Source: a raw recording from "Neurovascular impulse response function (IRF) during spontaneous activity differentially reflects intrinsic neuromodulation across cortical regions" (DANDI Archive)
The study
The authors use widefield imaging of the dorsal cortex in awake, head-fixed mice to ask whether the coupling between spontaneous neuronal activity and haemodynamics depends on neuromodulation.

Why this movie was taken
It is one of many resting-state recordings, collected with pupil, whisking and body movement as arousal measures; it was not chosen for what it shows. Female Thy1-jRGECO1a mouse with EEG electrodes, windows over both hemispheres, anterior up (the picture may be rotated or mirrored). No stimulus. Left: population neuronal calcium (jRGECO1a), -5.8 to +8.5% dF/F. Middle: norepinephrine (GRAB-NE), -3 to +3% dF/F. Right: total haemoglobin (blood volume, from reflectance), -2 to +2 uM. All show the same field as change from each pixel's clip median: brighter is more, so grey is not an absolute level. Black is outside the exposed cortex. Excerpt of 54 s, 181 frames, 0.3 s apart; in the middle and right panels every second frame is interpolated. Smoothed; single cells are not resolved. Fluorescence was corrected for haemoglobin absorption, but vessel artefacts can remain; motion and bleaching were not corrected for this movie. No scale. Pupil, as % of eye diameter: 29 at the start, 20 at the end (recording median 26).

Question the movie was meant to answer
During spontaneous activity, how do calcium, norepinephrine and blood volume vary over time and across cortex, and how are they related?

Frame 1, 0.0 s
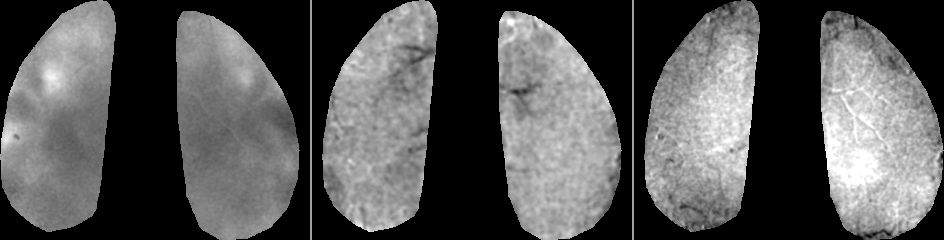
Three linked systems are being followed across both hemispheres of an awake mouse's dorsal cortex. Thy1-jRGECO1a reports calcium mainly in excitatory pyramidal neurons, pooling cell bodies and neuropil. GRAB-NE reports extracellular norepinephrine, released by widely branching locus coeruleus axons as arousal changes. Total haemoglobin reports blood volume, set largely by dilation of pial and penetrating arterioles. Active neurons normally recruit dilation over about a second, whereas norepinephrine can constrict arterioles through adrenergic receptors and also changes neuronal firing. The recording asks how these influences combine without a stimulus.

At the start, neurons are active in patches: a strong focus in the anterolateral cortex of one hemisphere has a weaker partner at a similar site in the other, as expected of callosally linked or commonly driven areas, and lateral cortex on the stronger side is also active. Apparent norepinephrine is already raised across both hemispheres, about 0.8% above its clip median, which fits a pupil above its recording median; the dark branching lines near the midline are probably vessel artefacts. Blood volume is high over medial cortex and reaches into posterior cortex of one hemisphere, where calcium is unremarkable, and a branching surface vessel stands out, possibly a dilated pial artery. This mismatch may reflect dilation outlasting activity from before the clip, but one frame cannot show that.

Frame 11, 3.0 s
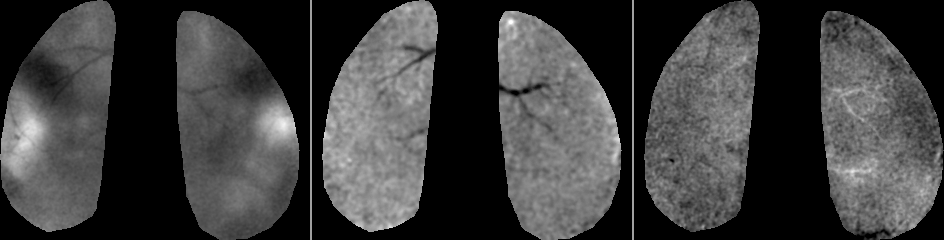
Pyramidal populations are switching on and off together in the two hemispheres, in bursts lasting under a second. The anterolateral focus and its partner fade by 0.6 s and return by 1.5 s, then much of anterolateral cortex falls quiet at 2.1 s, more deeply in one hemisphere. By 2.4 s both frontal and anterolateral cortices fire strongly, and by 3.0 s activity sits in lateral cortex farther back, with suppressed tissue just in front. This could be a travelling wave or sequential recruitment of separate areas. Callosal or shared thalamic drive probably keeps the sides matched, and the alternation resembles quiet-wakefulness up and down states.

Apparent norepinephrine falls from its raised start to about its median by 1.2 s and then wavers by only a few tenths of a percent, so no release surge accompanies these bursts. Its dark lines partly match vessels bright in blood volume, supporting residual absorption. Blood volume meanwhile drains from medial and posterior cortex over about 3 s, with no clear rise over the newly active areas; their dilation may simply lag. Apparent norepinephrine and blood volume fall together at first, the opposite of what constriction by release would give.

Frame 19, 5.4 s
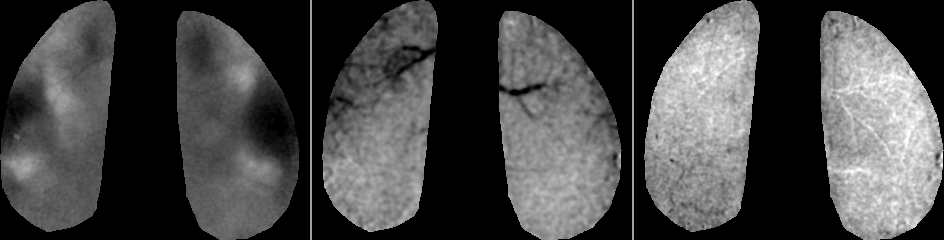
Lateral cortex keeps firing in bilateral bursts (3.0, 3.9 and 4.5 s), with a partial lull after each of the first two. By 5.4 s it is deeply silent in both hemispheres, while cortex just anteromedial and posterior stays moderately active. Anterolateral cortex is suppressed at 3.9 s and recovers as the lateral focus weakens at 4.2 s. This supports alternating recruitment of neighbouring areas more than one smooth wave. The silence is probably a down state, with synaptic input withdrawn or inhibition dominating.

Blood volume now rises broadly over about 2 s, more in one hemisphere, and a branching surface artery brightens toward lateral cortex. That delay fits dilation following the bursts, and explains high volume above momentarily silent neurons. Its breadth suggests summed activity or a shared vascular drive.

Norepinephrine shows no surge. It appears to dip by about 0.7% at 3.6 s, most anterolaterally, just as blood volume starts to rise, and recovers by 4.8 s. Its late anterolateral dimming in one hemisphere could be a real decline, but vessel-like lines darken there as blood volume rises, so residual absorption is likely for both dips.

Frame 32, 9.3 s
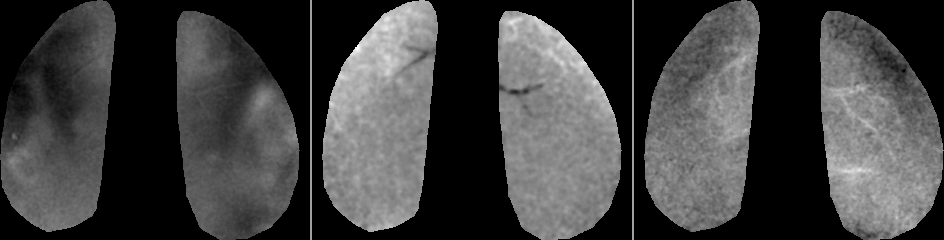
The cortex leaves its large, synchronous bursts for weaker, patchier firing as norepinephrine appears to rise. Silent lateral cortex rebounds in both hemispheres at 6.0 s, and activity shifts posterolaterally by 6.6 s while anterolateral cortex is deeply suppressed, so some spread as a wave remains possible. After broad lulls at 7.2 and 9.0 s only modest, less symmetrical patches return. An arousal shift desynchronizing the pyramidal population is conceivable, but the pupil does not widen.

GRAB-NE is lowest at about 6.6 s, recovers slowly, then jumps by about 1.2% between 7.8 and 8.4 s across both hemispheres and stays raised, most along the anterolateral edge. Blood volume falls in two steps. Anterolateral cortex drains between 6.0 and 7.2 s, after its neurons had gone quiet and while norepinephrine is still low, so lost dilatory drive fits and constriction by this release does not. Medial cortex goes on filling until 8.4 s, and blood volume then falls everywhere by 9.3 s.

This second fall trails the apparent norepinephrine rise by up to a second, an order that adrenergic constriction could produce, although quiet cortex would lose dilation too. Residual absorption probably exaggerates the anterolateral GRAB-NE rise; the rise over still-filling medial cortex is harder to dismiss.

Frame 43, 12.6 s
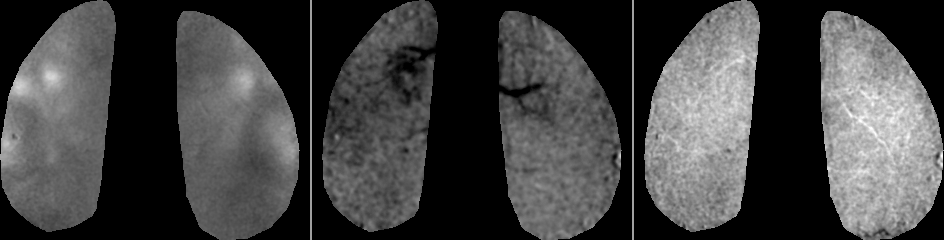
Pyramidal populations return to strong, bilateral bursting as norepinephrine appears to fall. Firing stays patchy at 9.9 s, mostly in one hemisphere. Anterolateral cortex on one side and more lateral cortex on the other fire together at 10.8 s, and the activity sits farther back by 11.4 s. Lateral cortex is quiet by 12.0 s, before paired anterolateral foci return. Callosal or shared thalamic drive probably restores this symmetry. The pupil did not widen during the preceding norepinephrine rise, so a brief arousal shift remains only a guess.

GRAB-NE starts to decline between 10.2 and 10.8 s, first in posterior and lateral cortex. Anterior cortex follows, and both hemispheres are low by 12.6 s, consistent with less locus coeruleus release and with reuptake.

Blood volume is lowest anterolaterally and starts recovering there by 10.8 s, too early to be caused by the burst at that moment. Most of the refill, with pial vessels brightening, comes between 11.4 and 12.6 s. Dilation about a second after the bursts fits neural drive, while the breadth and early start also fit relief from adrenergic constriction; both may contribute. Darkening along and around the GRAB-NE vessels suggests absorption exaggerates the fall.

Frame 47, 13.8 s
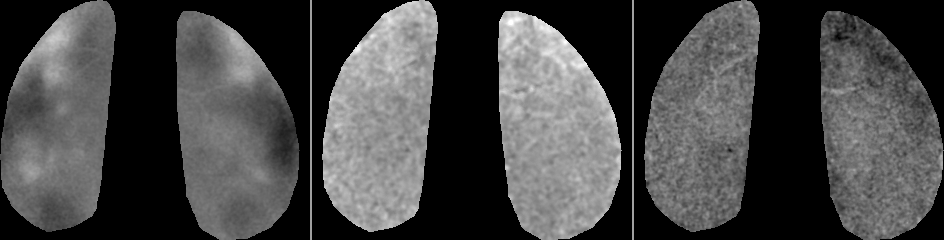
Norepinephrine appears to surge across both hemispheres as blood volume collapses, reversing the state at 12.6 s. GRAB-NE creeps up until 13.2 s, then climbs by about 1.7% by 13.8 s, highest along the anterior and anterolateral edges. Such breadth fits a locus coeruleus burst through its widely branching axons, and body movement rises in the same two seconds, although the pupil does not widen.

Blood volume is already slipping by 13.2 s, first at the anterior edge of one hemisphere, and falls everywhere by 13.8 s, while a few pial vessels stay relatively fuller. Adrenergic constriction usually needs about a second or more, so it may deepen this fall but probably did not start it. The near mirror-image timing and the body movement also suggest that residual absorption or brain movement inflates both changes.

Pyramidal populations fall quiet across anterior cortex and most of one hemisphere at 13.2 s. Paired anterolateral foci rebound at 13.5 s and activity shifts anteriorly, leaving lateral cortex suppressed, more deeply on one side. Strong bilateral patterning during this norepinephrine rise weakens my earlier suggestion that such rises desynchronize the cortex.

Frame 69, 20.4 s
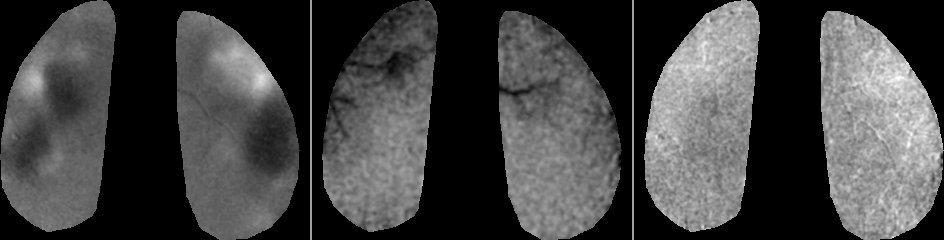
Lateral pyramidal populations of both hemispheres join in the strongest burst so far, and blood volume then rises across cortex as norepinephrine appears to fall. Firing is weak and patchy at 15.9–17.1 s, then intensifies bilaterally in anterolateral cortex at 18.9–19.2 s. It passes to lateral cortex, which peaks at 19.8 s, about 8% above median on both sides, and collapses within 0.3 s. By 20.4 s an anterolateral focus is active again, mainly in one hemisphere, beside deeply suppressed lateral cortex.

Blood volume swings up at 15.0 s, down at 16.2 s, back at 16.8 s and down again at 18.0 s without large matching calcium bursts, so it is not simply following local firing. The refill by 20.4 s follows the anterolateral burst by about a second and the lateral peak by about half a second, as fast, neurally driven dilation could, but it also covers less active medial cortex, suggesting a shared vascular drive.

GRAB-NE is raised at 18.6 s alongside synchronized firing, further weakening the desynchronization idea. Its fall begins anteriorly by 19.2 s, so relief from constriction may help the refill, though dark vessels again indicate absorption.

Paired bright and dark vessel edges at 16.2 and 20.4 s point to brain movement, so my earlier readings of bright vessels as dilated arteries are less secure.

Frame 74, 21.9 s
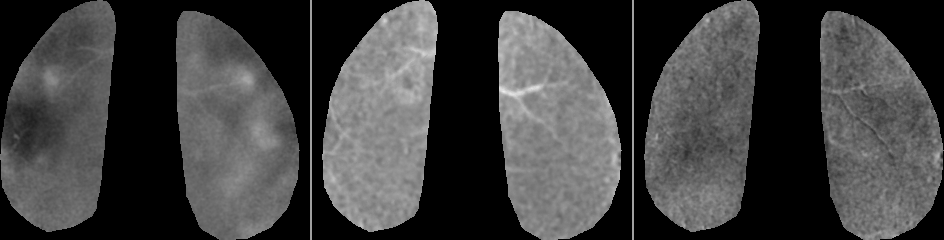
Blood volume and apparent norepinephrine swing in opposite directions again, while pyramidal firing passes between neighbouring areas. The anterolateral foci switch off by 20.7 s as posterolateral cortex fires on both sides. Most cortex is quiet at 21.0 s, then patches reappear bilaterally by 21.3 s and peak around 21.6 s. Lateral cortex of one hemisphere stays deeply suppressed while its counterpart fires, so callosal or shared thalamic drive does not always match the two sides.

GRAB-NE stays low anteriorly until 21.0 s, then rises across both hemispheres, while blood volume falls broadly by 21.9 s. Interpolation leaves no resolvable lead. Adrenergic constriction usually lags release, so it probably did not start this fall; lost dilatory drive after the earlier firing could. The renewed firing has not yet produced a refill.

Vessels in GRAB-NE flip from dark to bright, and faint bright vessels enter the calcium map, so residual absorption probably inflates the norepinephrine rise, especially anteriorly.

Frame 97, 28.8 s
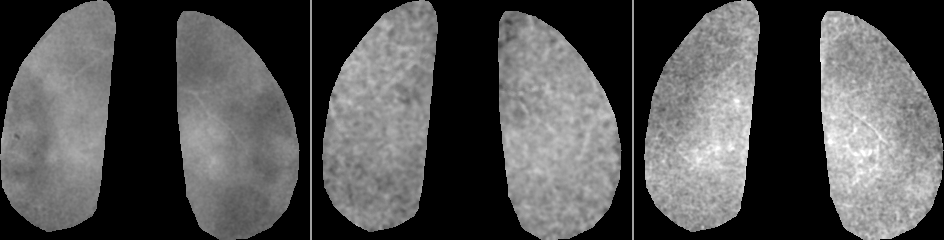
Medial cortex of both hemispheres joins in a broad pyramidal burst, and medial and posterior vessels reach their strongest filling since the start of the clip. Lateral and anterolateral populations burst at 22.5–22.8 s and anterolateral ones again, more weakly, at 26.4 s. By 27.6 s activity sits posterolaterally. Firing then spreads inward from 27.9 s and peaks medially at 28.2 s, nearly 6% above median on both sides, before fading to moderate levels by 28.8 s. Whisking is slightly raised over these seconds, so a small movement or rise in arousal may have recruited medial areas.

Blood volume is very low at 22.2 s, recovers by 24.0 s, wavers, and drains again to 27.0 s. It then rises everywhere by 27.6 s and keeps rising medially to about 28.8 s while anterolateral cortex empties. The rise starts before the medial burst, so that burst cannot have triggered it; the earlier firing or a shared vascular drive may have. Its continuation exactly over the medial tissue that fired, lasting past the burst, fits local neurally driven dilation. Fine branching vessels fill together with little dark edging, favouring real dilation over movement here.

Apparent norepinephrine opposes blood volume until 27.6 s, but then recovers as volume peaks, and its dark vessels fade. Relief from constriction or simple absorption therefore cannot explain the whole relationship, as my earlier mirror-image reading implied.

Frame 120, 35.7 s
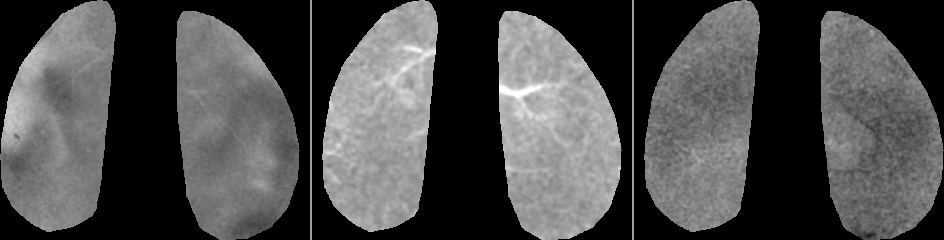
Pyramidal firing again passes between lateral and anterolateral cortex, then bilateral bursts are accompanied by brief filling and emptying of the vessels. Anterolateral edges fire at 30.0 s. Lateral populations are deeply silent at 31.2 s and rebound from 31.8 s, peaking first in one hemisphere and at 33.0 s in the other. Frontal and anterolateral cortex fire together at 33.3 s and anterolateral and lateral cortex again, strongly on both sides, at 34.5–35.1 s.

Blood volume drains first anterolaterally, near the silenced tissue, while medial cortex stays full at 30.0 s. It refills everywhere by 34.2 s, about a second after the burst at 33.3 s, as neurally driven dilation should. It falls again by 35.4 s, when the second burst should have sustained dilation, so a shared vascular drive probably overrides local control here.

Apparent norepinephrine is raised anteriorly at 30.0 s and starts falling at 33.6 s, before the refill. It plunges by 34.8 s and rebounds by more than 2% at 35.4 s. Release and reuptake could contribute, but so abrupt a jump together with the blood-volume fall suggests vascular absorption or movement inflates it. Anterior vessels turn bright at 34.8 s while the tissue is still at its lowest, so those vessels do not follow the tissue signal. Equally high medial blood volume at 28.8 s brought no such plunge, so blood volume alone cannot explain it.

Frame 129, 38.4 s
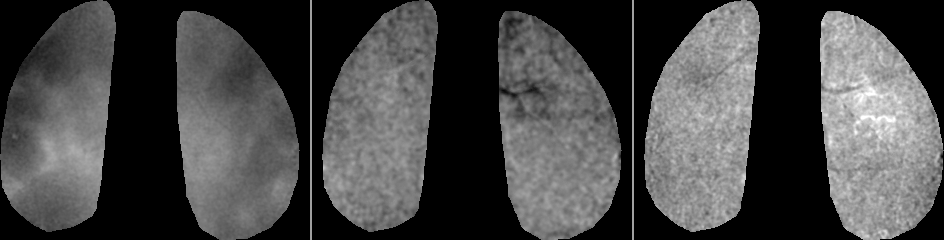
Pyramidal activity passes backward through both hemispheres and then jumps forward again. The anterolateral edges fire at 36.0 s, lateral cortex of mainly one hemisphere at 36.6 s, and anterolateral cortex again by 36.9 s. Lateral cortex fires on both sides at 37.5 s and a band posteromedial to it by 37.8 s, as anterolateral cortex falls into its deep silence, probably a down state. At 38.1 s frontal and anterolateral cortex rebound on both sides before fading at 38.4 s. The ordered backward shift revives the travelling-wave reading that I had downplayed, but the sudden rebound favours relayed recruitment of neighbouring areas.

Blood volume edges up along the anterolateral rim from about 36.6–37.2 s, roughly a second after it fired at 36.0 s. The main refill comes only between 37.8 and 38.4 s, about a second after the lateral burst, as neurally driven dilation should. By 38.4 s it is high everywhere, including over silent cortex, which again suggests a shared vascular drive. Paired bright and dark vessel edges in one hemisphere indicate movement there.

Apparent norepinephrine is at its highest so far at 36.0 s, then falls anteriorly by 37.2 s and broadly by 37.8 s, before the refill, so relief from constriction could help. It then partly recovers while blood volume still rises, so simple absorption cannot explain everything; the dark anterior vessels remain suspect.

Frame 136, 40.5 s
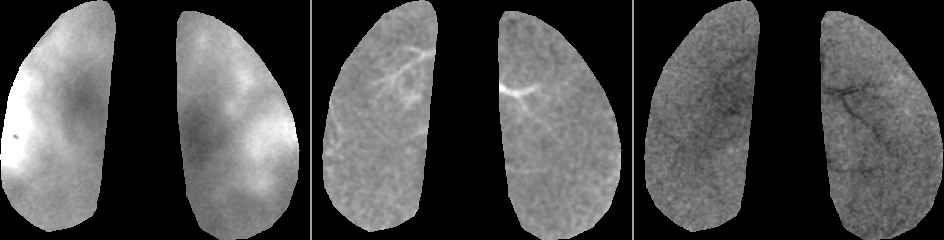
Lateral pyramidal populations swing from deep silence into the broadest bilateral burst so far, with about a fifth of the exposed cortex more than 5% above median, while blood volume collapses and apparent norepinephrine rises. Paired lateral foci and smaller frontal ones fire at 39.0 s, anterolateral cortex is silent by 39.6 s, and activity flips between anterolateral and lateral cortex until lateral and anterolateral cortex ignite together between 40.2 and 40.5 s, while medial cortex stays weak. This looks like a down-to-up transition, probably synchronized by callosal or shared thalamic drive. Because both areas fire at once, their alternation is not obligatory.

Blood volume peaks around 39.0 s and is low everywhere by 40.2 s, so its fall precedes the large burst and cannot result from it; any refill should lag. Surface vessels darken without obvious paired edges, favouring real emptying over movement.

GRAB-NE climbs from about 39.6 s across both hemispheres. Release is plausible, but adrenergic constriction is probably too slow to have started this fall. Its bright vessels, faintly mirrored in calcium at 39.9–40.2 s, indicate residual absorption inflating the rise.

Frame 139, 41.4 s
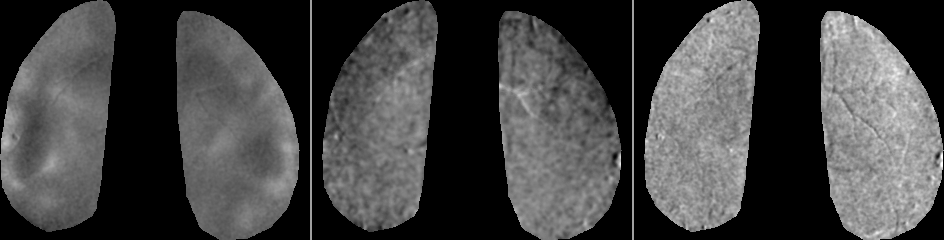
The broad lateral burst collapses within 0.3 s, and blood volume then refills across both hemispheres by 41.4 s. Lateral and anterolateral pyramidal populations are suppressed on both sides at 40.8 s while medial cortex becomes moderately active, so the burst probably ends in a down state as drive shifts medially. At 41.1 s weak patches appear medially in one hemisphere and posterolaterally in both. By 41.4 s the lateral rim is firing beside a still-silent strip.

Blood volume is already higher anterolaterally in one hemisphere at 40.8 s, while medial and posterior cortex remain drained. This order and the roughly one-second lag fit neurally driven dilation, as expected after the burst, but filling over weakly active medial cortex again suggests a shared vascular drive.

GRAB-NE falls mainly anteriorly and laterally, remaining higher medially although blood volume rises there too, so reduced release and relief from constriction may contribute. Paired vessel edges at 41.4 s indicate movement, and interpolation at 41.1 s prevents ordering the two changes.

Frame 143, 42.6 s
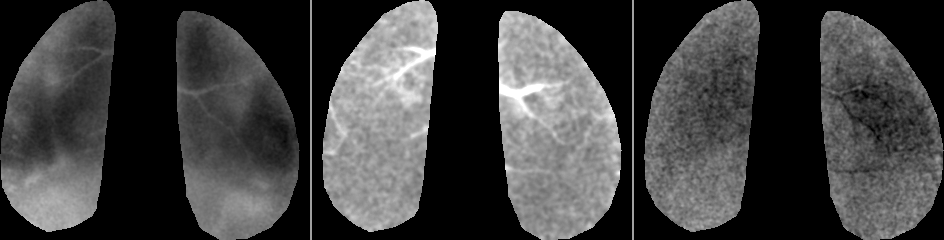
Pyramidal firing moves backward through both hemispheres as blood volume collapses again, and then apparent norepinephrine surges. Anterolateral cortex fires on both sides at 41.7 s, lateral cortex of one hemisphere and posterolateral cortex of the other at 42.0 s, and posterior cortex by 42.6 s, leaving lateral and much of medial and frontal cortex deeply silent. This again fits a travelling wave trailed by a down state, or relayed recruitment.

Blood volume is already falling by 42.0 s, most in anteromedial cortex. By 42.6 s the anterior and middle territories are drained and branching surface vessels have darkened, probably as arteries constrict, while posterior cortex stays fuller.

GRAB-NE in the tissue is low or still falling at 42.0 s, then jumps everywhere by 42.6 s. Constriction by this release therefore cannot have started the emptying, though it could prolong it. Absorption alone also fits poorly: tissue signal does not rise with the first emptying, and later rises over the fuller posterior cortex. Vessels that brighten early, also in calcium, remain artefact.

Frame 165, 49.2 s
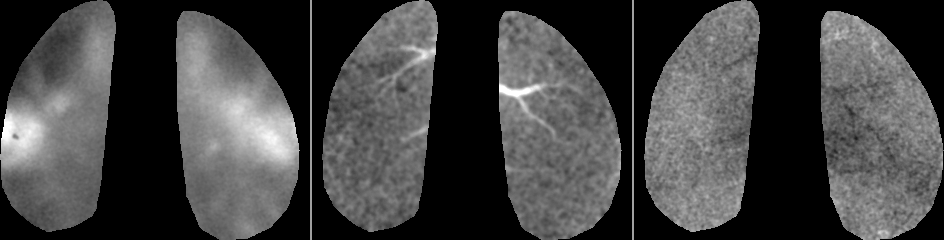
Medial vessels stay emptied for about 5 s while the anterolateral rim refills and drains again, and apparent norepinephrine swings up and down across the cortex. Lateral cortex of one hemisphere bursts very strongly at 42.9 s. Anterior and posterolateral pyramidal populations fire by 43.8 s on either side of a silent strip. Lateral cortex is suppressed by 45.6–45.9 s, then bursts in one hemisphere at 46.8 s and the other at 47.4 s, and fires strongly in both at 49.2 s.

Blood volume rises along the anterior and anterolateral rim to a peak near 45.0 s and is lost again by 46.2 s. The medial core and its branching surface vessels stay dark through 48.0 s, which favours sustained constriction over movement. GRAB-NE is highest medially at 44.4 and 46.2 s, so release may have prolonged this constriction. Weak medial firing would withhold dilation at first, but medial neurons are moderately active at times from 46.2 s without prompt refilling.

Medial filling starts by 48.6 s, before the 49.2 s burst and while apparent norepinephrine is briefly rising, so neither that burst nor a simultaneous norepinephrine fall started it. Medial firing around 47.4–48.3 s, or delayed relief from constriction, may have. At 49.2 s GRAB-NE is moderately low laterally but near its median over the medial cortex that remains most drained; its persistently bright vessels remain suspect.

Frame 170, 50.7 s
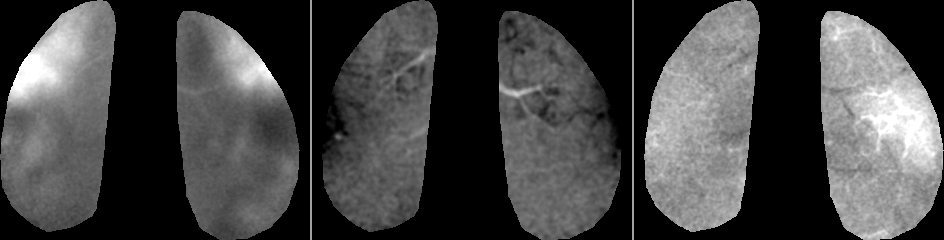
Blood vessels now fill most strongly over cortex that has just fired, a clear local neurovascular response. Lateral pyramidal populations burst on both sides until 49.8 s while anterolateral cortex becomes deeply suppressed. The burst collapses by 50.1 s and the pattern reverses: by 50.7 s anterolateral cortex fires strongly beside silent lateral cortex, again suggesting alternating neighbouring areas.

Blood volume begins rising laterally in one hemisphere by 49.8 s and is intense there by 50.4 s, about 1.7 uM above its median, with fine branches filling together, as expected of arterioles dilating about a second after the burst began. The other hemisphere fills about half as much despite a similar burst, so local firing alone does not set the size; vascular state or supply may differ. Medial cortex also refills, although some larger vessels stay dark.

GRAB-NE falls broadly only between 49.8 and 50.4 s, so this decline probably did not start the dilation. Its dark lateral edges and vessels suggest residual absorption, but the edge also darkens in the less strongly filling hemisphere, so reduced release remains possible.

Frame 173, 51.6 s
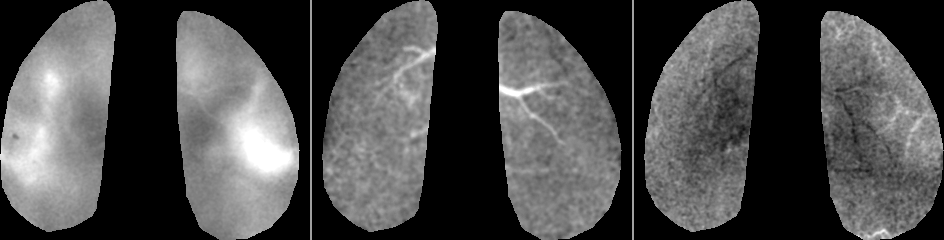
Blood volume falls across the whole cortex as apparent norepinephrine rises, just as lateral pyramidal populations ignite again. The anterolateral foci are still strong at 51.0 s and fade by 51.3 s, first in one hemisphere. Much of medial and anteromedial cortex is deeply quiet by then, while activity persists along the lateral rim. Between 51.3 and 51.6 s lateral and posterolateral cortex of both hemispheres fires, and cortex-wide activity reaches its highest mean so far. It is concentrated in one intense lateral patch on one side and more diffuse opposite, so cross-hemisphere drive synchronizes these bursts without equalizing their pattern. Anterolateral cortex of one hemisphere fires too, so neighbouring areas do not always alternate.

Blood volume drops by about 0.6–1.1 uM everywhere. The local filling shrinks to a few bright branches by 51.6 s, consistent with dilation ending after the 49.8 s burst, and medial cortex, which had refilled least, is drained again. Refilling from the new burst would be expected later. The recent anterolateral firing brings no clear new filling, although that region drains less than medial cortex.

GRAB-NE rises fairly evenly, by about 1.2%, between 51.0 and 51.6 s. Some real release is possible, but both changes are cortex-wide and interpolation hides which came first, so absorption or movement remains an alternative; GRAB-NE vessels brightening where blood vessels darken remain artefact.

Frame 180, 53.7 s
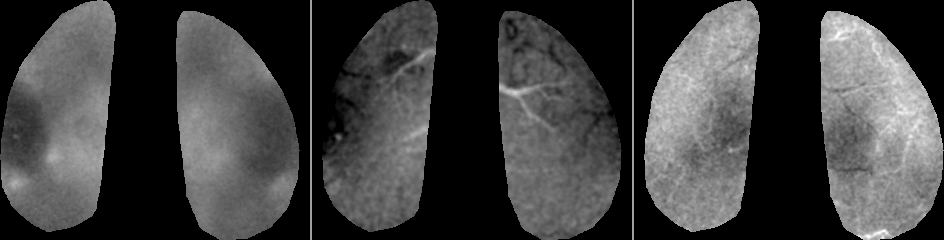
Lateral and anterolateral pyramidal populations trade places once more, and blood volume refills around a medial core that stays drained. As the lateral burst fades, anterolateral cortex falls into deep bilateral silence by 52.2 s, while lateral cortex ignites behind it and fires strongly on both sides by 52.5–52.8 s. By 53.1 s the pattern has reversed, anterolateral, frontal and medial cortex fire together at 53.4 s, and by 53.7 s only moderate medial activity remains beside silent lateral cortex. This sharp swap favours alternating neighbouring networks here, probably with paired down states, over one smooth wave.

Lateral vessels of both hemispheres refill by 52.8 s, about a second after the 51.6 s burst, as predicted, and fullest in the hemisphere with the more intense focus. Filling over silent anterolateral cortex again requires a shared vascular drive.

Apparent norepinephrine falls first anterolaterally in one hemisphere by 52.2 s, then broadly by 52.8 s. The pupil is small, but it has stayed near 20% through earlier norepinephrine swings of this size, so it does not confirm low release. GRAB-NE stays higher over medial cortex, so lingering constriction could hold the medial core empty. Dark vessels and edges keep absorption a strong alternative.

